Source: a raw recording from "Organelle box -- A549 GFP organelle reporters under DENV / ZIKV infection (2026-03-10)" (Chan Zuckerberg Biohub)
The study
Live A549 human lung adenocarcinoma cells, each well carrying one GFP-tagged organelle marker, are imaged every 6 h in two uninfected wells, a Dengue-virus well and a Zika-virus well, as a collection for comparing organelles and cell shape with and without infection.

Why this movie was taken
It is one uninfected control field (well A3) of the ACTB set, which has 31 control, 16 Dengue and 15 Zika fields. Nobody chose it for what it shows. Left panel: GFP-tagged ACTB, a marker for the actin cytoskeleton, spinning-disk confocal, maximum projection that may not span the whole cell depth; gamma 0.7, fixed contrast, brightest parts can saturate. Right panel: label-free phase of the same field, one plane, reconstructed from brightfield. No nuclear, membrane or infection channel is shown. Scale 0.353 µm per pixel. Four frames, at 0, 6, 12 and 18 h after the first; filming began a few hours after virus was added to the infected wells. Cells can move, divide or detach unseen between frames. No correction for bleaching, drift or focus; fields of one well may overlap and are not independent replicates.

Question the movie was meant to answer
Over 18 h without virus, what happens, if anything, to the number, shape and arrangement of the cells and to the level and distribution of their ACTB signal?

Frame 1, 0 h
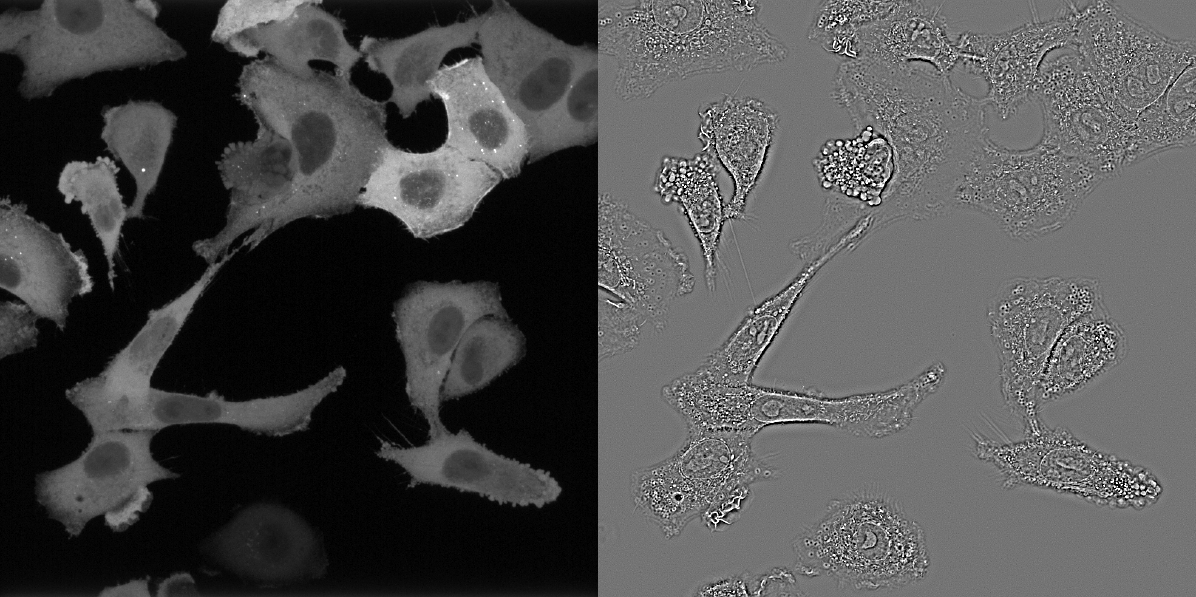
A549 cells are epithelial-like lung carcinoma cells that, when sparse, crawl and divide while keeping loose contacts with their neighbours. Their β-actin cycles between soluble monomer and filaments. Polymerisation pushes out lamellipodia, ruffles and filopodia, while myosin II pulling on the filaments retracts the rear. GFP-ACTB reports both pools, so its level is not a measure of filament alone. Without virus, this field shows how much cells change through migration, growth and division, the baseline for the Dengue and Zika wells.

Roughly twenty cells, some cut by the field border, occupy an island and scattered small groups with ample free space. Most ACTB signal is diffuse in the cytoplasm and lower over nuclei, as expected for a large soluble pool; stress fibres are not conspicuous. Enrichment at ruffled margins marks active cortex, and thin fibres behind tapered tails suggest recent retraction. Two adjoining island cells are much brighter than their neighbours and one isolated cell is very dim, probably reflecting differences in tagged-actin expression, with thickness and focal height contributing.

A cell against the large spread island cell is covered in blebs, most clearly in phase, and a small tapered cell blebs at its broad end. Such blebbing may be contractile motility, spreading after division or early death; later frames may distinguish these.

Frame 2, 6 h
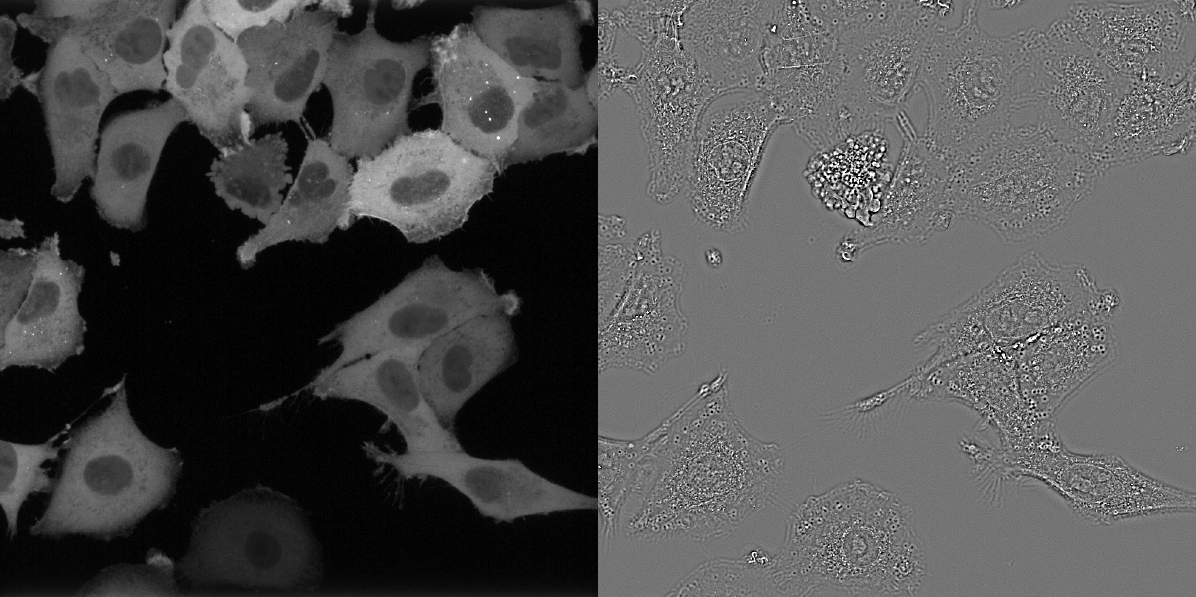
The cells have rearranged by crawling, and local contacts have formed and broken within 6 h. The elongated cells spanning the gap between groups no longer occupy it. The upper island is more crowded, and the pair beyond the gap now has a third cell against it. Fine fibres trailing back toward the vacated gap suggest this cell migrated in, probably from the elongated group, although division cannot be excluded. Visible nuclei are only slightly more numerous, about 21 against 19, which entry across the border could explain, and none is obviously in mitosis.

A blebbed cell still sits beside the island, probably the same one, with blebs around most of its margin. By contrast, the small tapered blebbing cell is no longer recognisable and the spindle-shaped cell, blebbed at its blunt end at 0 h, now has smooth edges, so blebbing here can be transient. Persistence in one cell makes brief post-division blebbing less likely there, but sustained contractility and slow death remain possible. A smaller neighbour with a lobed or double nucleus has replaced the large spread cell beside it, without evidence of how either change arose.

ACTB remains mostly diffuse with enriched ruffles and tails. The dim cell stays in place. Of the two bright neighbours one stays very bright, while the other has lost about a quarter of its brightness but less of its total signal as it spread, so thinning accounts for part of the drop and brightness is not expression alone.

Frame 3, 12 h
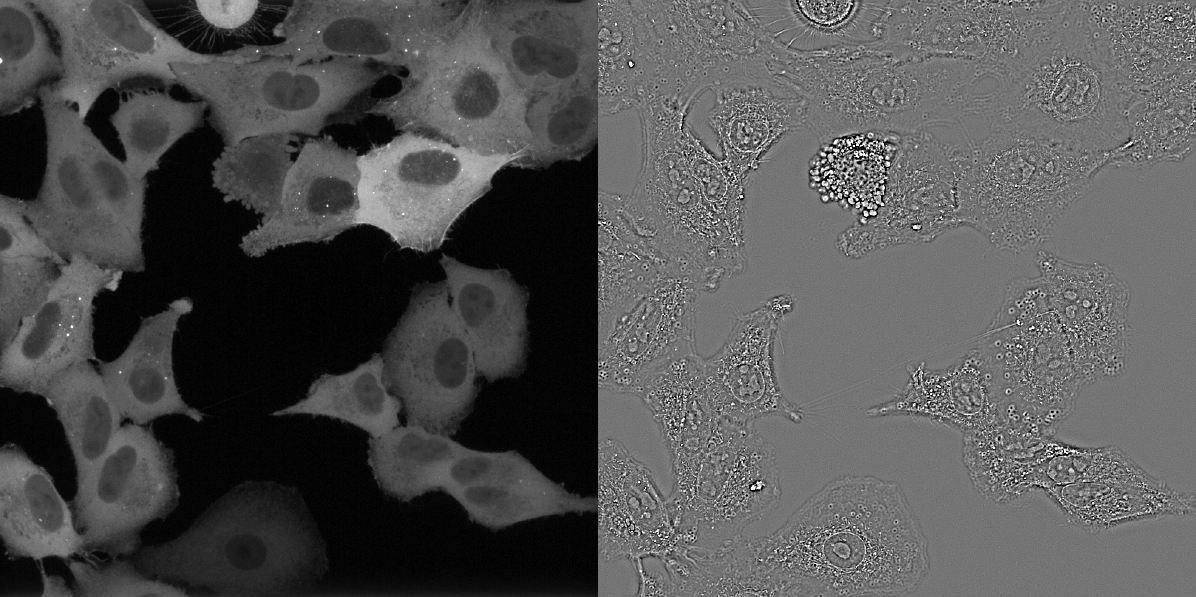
Cell number is now rising, probably through division as well as migration: about 28 nuclei or mitotic figures are visible, against 21 at 6 h. At the upper border a cell has rounded into a compact, ACTB-bright ball held by radiating retraction fibres, as A549 cells do when entering mitosis. A narrow bar within it excludes ACTB, as an edge-on chromosome plate would, so metaphase is likely, although chromosomes are unlabelled and the border cuts the cell. The group around the spindle-shaped cell has gone from four visible nuclei to about six, including a close pair within the formerly single spindle-shaped outline. Division there is likely, though unseen entry cannot be excluded. A cell at the opposite side of the gap appears to have two nuclei, either binucleate or two cells with an unresolved border.

Crawling has made the cells on that side a more continuous cluster, while the central gap stays open, crossed only by faint fibres.

The blebbed cell is still attached after 12 h, which argues against rapid apoptosis but not slow injury. Its neighbour's nucleus now looks single and indented, favouring a lobed nucleus if this is the same cell. ACTB remains largely diffuse. The dim cell has roughly doubled its area since 0 h with only a slight rise in signal per area. The less bright of the two formerly bright neighbours has spread further and dimmed, yet its total signal is about what it was at 0 h, so spreading has diluted its actin rather than removed it.

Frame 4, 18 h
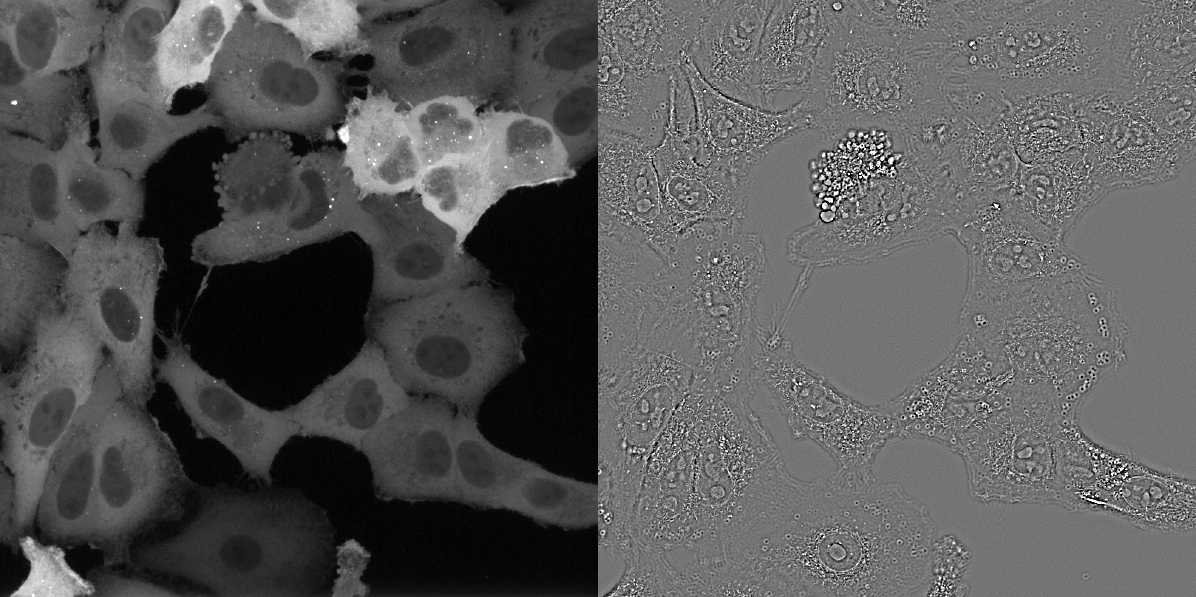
Over these 6 h, crawling and probably division have joined the separate groups into a network. The group around the spindle-shaped cell now broadly contacts the island, and the tapered cell across the gap has advanced about 25 µm to meet the small pointed cell, so a chain of cells encloses most of the central gap.

Where a ball-shaped cell sat at the upper border, two flattened, ACTB-bright cells now lie nearby. They are probably its daughters, favouring mitosis over detachment. The two close nuclei that seemed to share one outline at 12 h now lie in two cells with a visible border, so that cell was probably not binucleate. The bright island cell and its moderately bright neighbour, which is no longer recognisable, have given way to four bright cells, several with lobed nuclei. The four together hold about as much ACTB signal as those two did, roughly 10% more, in a slightly smaller area, whereas the bright cell alone held little more than half. Ordinary division of both into more compact, thicker daughters is therefore the simplest explanation, although 6 h gaps hide lineage and entry.

The blebbed cell remains attached, and its neighbour's nucleus now curves into a crescent around it, suggesting compression by an overlying or partly enclosed cell. Across most cells, ACTB remains diffuse with ruffled margins, and the dim cell spreads further yet stays dim: without virus, rearrangement and cell-to-cell differences are already substantial.

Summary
A549 cells move by polymerising actin at ruffled margins and contracting their rear with myosin, and they grow and divide while making and breaking loose contacts. At 0 h, just over twenty cells, some cut by the border, occupied an island and scattered groups. By 6 h, crawling had emptied the gap spanned by elongated cells and crowded the island. At 12 h, a rounded, ACTB-bright cell held by retraction fibres, with a plate-like bar free of ACTB, was probably in metaphase, and the group around the spindle-shaped cell had gained nuclei. By 18 h, two bright, flattened cells lay near where the ball had been, four bright cells occupied the place of two brighter-than-average island neighbours, and about thirty-five cells, thirty with visible nuclei, formed a network around most of the central gap. Division probably contributed, although no chromosome separation was seen and cells could cross the border. ACTB remained mostly diffuse, as expected of a large monomer pool, with enrichment at ruffles and retracting tails. One cell stayed blebbed and attached throughout.

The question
The movie answers this partly. Visible nuclei rise from about 19 to 21, 28 and 30, and the area covered by cells from about 42% to 71%, but division and entry cannot be separated. Arrangement changes clearly: scattered groups at 0 h become a connected network by 18 h, and many elongated or tapered cells give way to broader, touching ones. ACTB distribution within most cells barely changes. Total ACTB signal rises by about half as cells cover more of the field, while the median signal per cell-covered area falls by about a fifth. Three other control fields show a fall of about 5–20%, so spreading and thinning, bleaching or focus are likelier than a specific loss of actin. Differences between cells are much larger, and the bright cells vary in number and position. One field is no replicate set, and infection effects need comparison with the other wells.

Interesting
1. The four bright cells at 18 h together hold about as much ACTB as the bright cell and its moderately bright neighbour at 12 h, so two ordinary divisions are the simplest reading. Their lobed nuclei are not strong evidence of multipolar division: lobed nuclei occur in other control fields, including a pair seen 6 h after a metaphase cell. Immigration is not excluded. Imaging every 5–10 min with labelled histone and centrosomes would show the lineage and spindle.

2. The blebbed cell survives 18 h against a neighbour, or succession of neighbours, whose nucleus is crescent-shaped at 18 h. A crescent-shaped host nucleus is typical of entosis, but so is a vacuole around the inner cell (PMC7563411); none is clear here, and part of the blebbed margin still faces open space. Partial engulfment is only a guess and simple overlap could explain it. Confocal stacks with membrane and lysosome markers, plus a viability dye and ROCK inhibition, would distinguish them.

3. The dim cell more than doubles its area, from roughly 850 to 2,100 µm², yet its signal per area rises slightly rather than diluting, so its total ACTB signal grows about threefold while it stays far dimmer than most cells. Its granules, spread through the cell body at 0 h, gather round the nucleus from 6 h as the margin flattens. Low tagged-actin expression is likely, with thinness contributing; the granules may be vesicles or organelles. Total-actin staining, a volume dye and organelle markers would test this.

